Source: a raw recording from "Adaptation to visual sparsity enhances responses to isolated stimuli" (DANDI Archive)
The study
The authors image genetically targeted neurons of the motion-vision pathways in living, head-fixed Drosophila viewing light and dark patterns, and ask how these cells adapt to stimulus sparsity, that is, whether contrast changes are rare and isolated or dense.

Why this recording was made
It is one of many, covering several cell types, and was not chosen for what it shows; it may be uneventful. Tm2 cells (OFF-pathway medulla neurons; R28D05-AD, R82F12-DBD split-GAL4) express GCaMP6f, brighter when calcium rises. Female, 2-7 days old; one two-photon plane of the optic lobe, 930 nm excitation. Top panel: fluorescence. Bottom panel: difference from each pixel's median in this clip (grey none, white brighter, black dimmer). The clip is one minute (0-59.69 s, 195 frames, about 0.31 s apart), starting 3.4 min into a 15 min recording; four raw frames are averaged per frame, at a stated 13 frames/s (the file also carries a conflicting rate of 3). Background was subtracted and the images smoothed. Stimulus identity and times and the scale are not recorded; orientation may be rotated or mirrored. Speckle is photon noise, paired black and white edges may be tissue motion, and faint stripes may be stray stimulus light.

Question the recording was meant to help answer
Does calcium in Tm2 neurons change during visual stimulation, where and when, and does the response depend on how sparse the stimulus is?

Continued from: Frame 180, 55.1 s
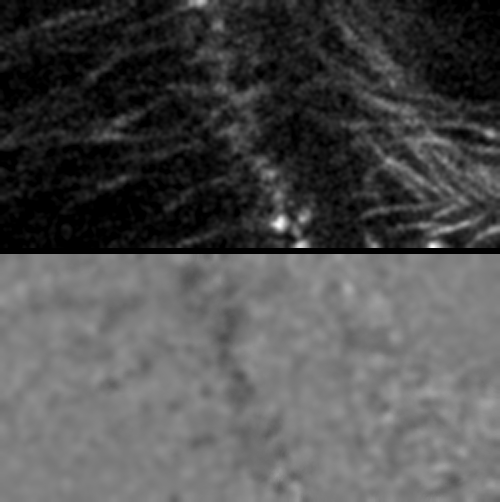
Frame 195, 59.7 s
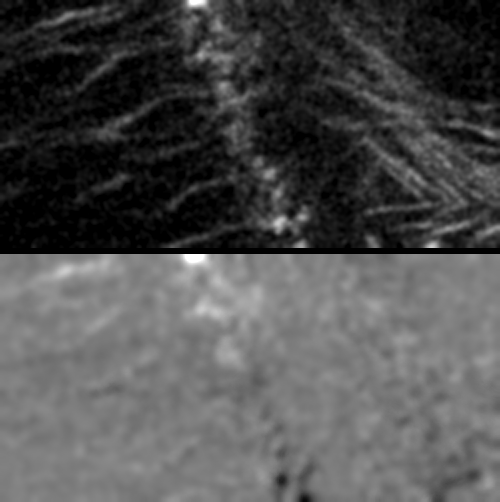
Tm2 activity moved across different groups of columns, ending with near arbors, among the dimmest at 55.1 s, as the most active. At 55.7-56.0 s a middle arbor rose by about 40-45% with a neurite pointing toward it up by about 60% and almost no axon change, probably one cell's calcium transient; by 56.6 s it had gone. At 56.9 s far and middle arbors, the fork and some axons rose together for one frame, the far ones by about half. A weaker far signal remained at 57.2 s, and at 58.2 s the far tip was a third above median with the fork. A middle arbor was highest at 58.5 s, middle and near arbors were both raised at 59.1 s, and at 59.7 s the excess was mainly in near arbors and neurites beside them.

L2 drive reaching successive columns could explain the far-to-near order after 58.2 s. However, the tissue swung toward the neurite side at 59.1-59.4 s, axons striped and the far tip changed outline, so a tilt through focus could raise the near end and lower the far end together.

Over the minute, local calcium transients are likely, especially where one neurite and its arbor rose without the axons. Their visual origin and any dependence on sparsity remain untestable without stimulus times.

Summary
Tm2 neurons relay local darkening: from other work, L2 excites them, calcium enters, and their lobula terminals drive T5. Here, probable medulla arbors and the neurites reaching them showed brief, uneven GCaMP6f changes. One near-end neurite and its arbor rose together at 3.7, 8.6, 19.4 and 20.9 s, and far varicosities flared at 11.7 s. Multicolumn rises came at 25.2 s and 28.6-28.9 s. From about 28.5 s the far half fluctuated around a higher level, with strong spells at 31-33, 39.4-39.7, 44.9-48.0 and 50.8-51.4 s, and briefer rises to the end. At 59.7 s near arbors were raised and the far tip dark. In most of the largest far-end rises axons brightened with the arbors while the tissue lay toward the axon side, and abrupt losses at 30.2, 48.3, 51.7 and 55.1 s came as it moved back. Focus changes therefore probably account for much of the shared signal.

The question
The movie answers this partly for calcium, and not at all for visual drive or sparsity. Calcium probably changed locally in Tm2 arbors. The best evidence is where one neurite or arbor changed without the axons or its neighbours: the repeated near-end pair, the far flare at 11.7 s, a far arbor with its neurite at 25.2, 38.2 and 39.4 s, a middle arbor at 44.0-45.2 and 48.0-48.6 s, and another with its neurite at 55.7-56.0 s. The long far-end plateaus are weaker evidence. In two other Tm2 recordings of this study, flashes along the whole band were mostly two- to fivefold, usually faded over 0.6-1.2 s and hardly involved axons; no event here reached that size along the band. Without stimulus times, spontaneous activity cannot be excluded, nor sparse and dense periods compared.

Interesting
1. One near-end neurite and its arbor rose together at least four times in the first 21 s, out of step with the far arbors and unrelated to tissue displacement. A receptive field crossed repeatedly by dark elements, or spontaneous activity, could cause this. Confidence that it is calcium is moderate. Mapping that cell's receptive field with isolated dark flashes would test the visual explanation.

2. Middle and far arbors, the fork and axons tended to brighten together when the tissue lay toward the axon side and to dim when it lay the other way. Movement through focus is the simplest cause; activity linked to the fly's own movement is another, since an octopamine agonist that mimics an active state alters another T5 input, Tm9 [PMC8371135]. Confidence in a large focal part is moderate. A calcium-insensitive reference fluorophore, volumetric imaging and tracking of the fly's movements would separate these.

3. Arbor activity sometimes seemed to pass along the band, as from the far tip to middle arbors at 31.7-32.9 s and far to near at 58.2-59.7 s, but most arbors rose in the same frame and no order held across the band. Moving edges or tilt could cause the exceptions. Confidence is low. Showing edges in opposite directions with faster, volumetric imaging would test it. Dips below median in far arbors (25.8, 53.2 s) resemble their usual level in the first half, so they do not establish that brightening withdrew tonic calcium entry.

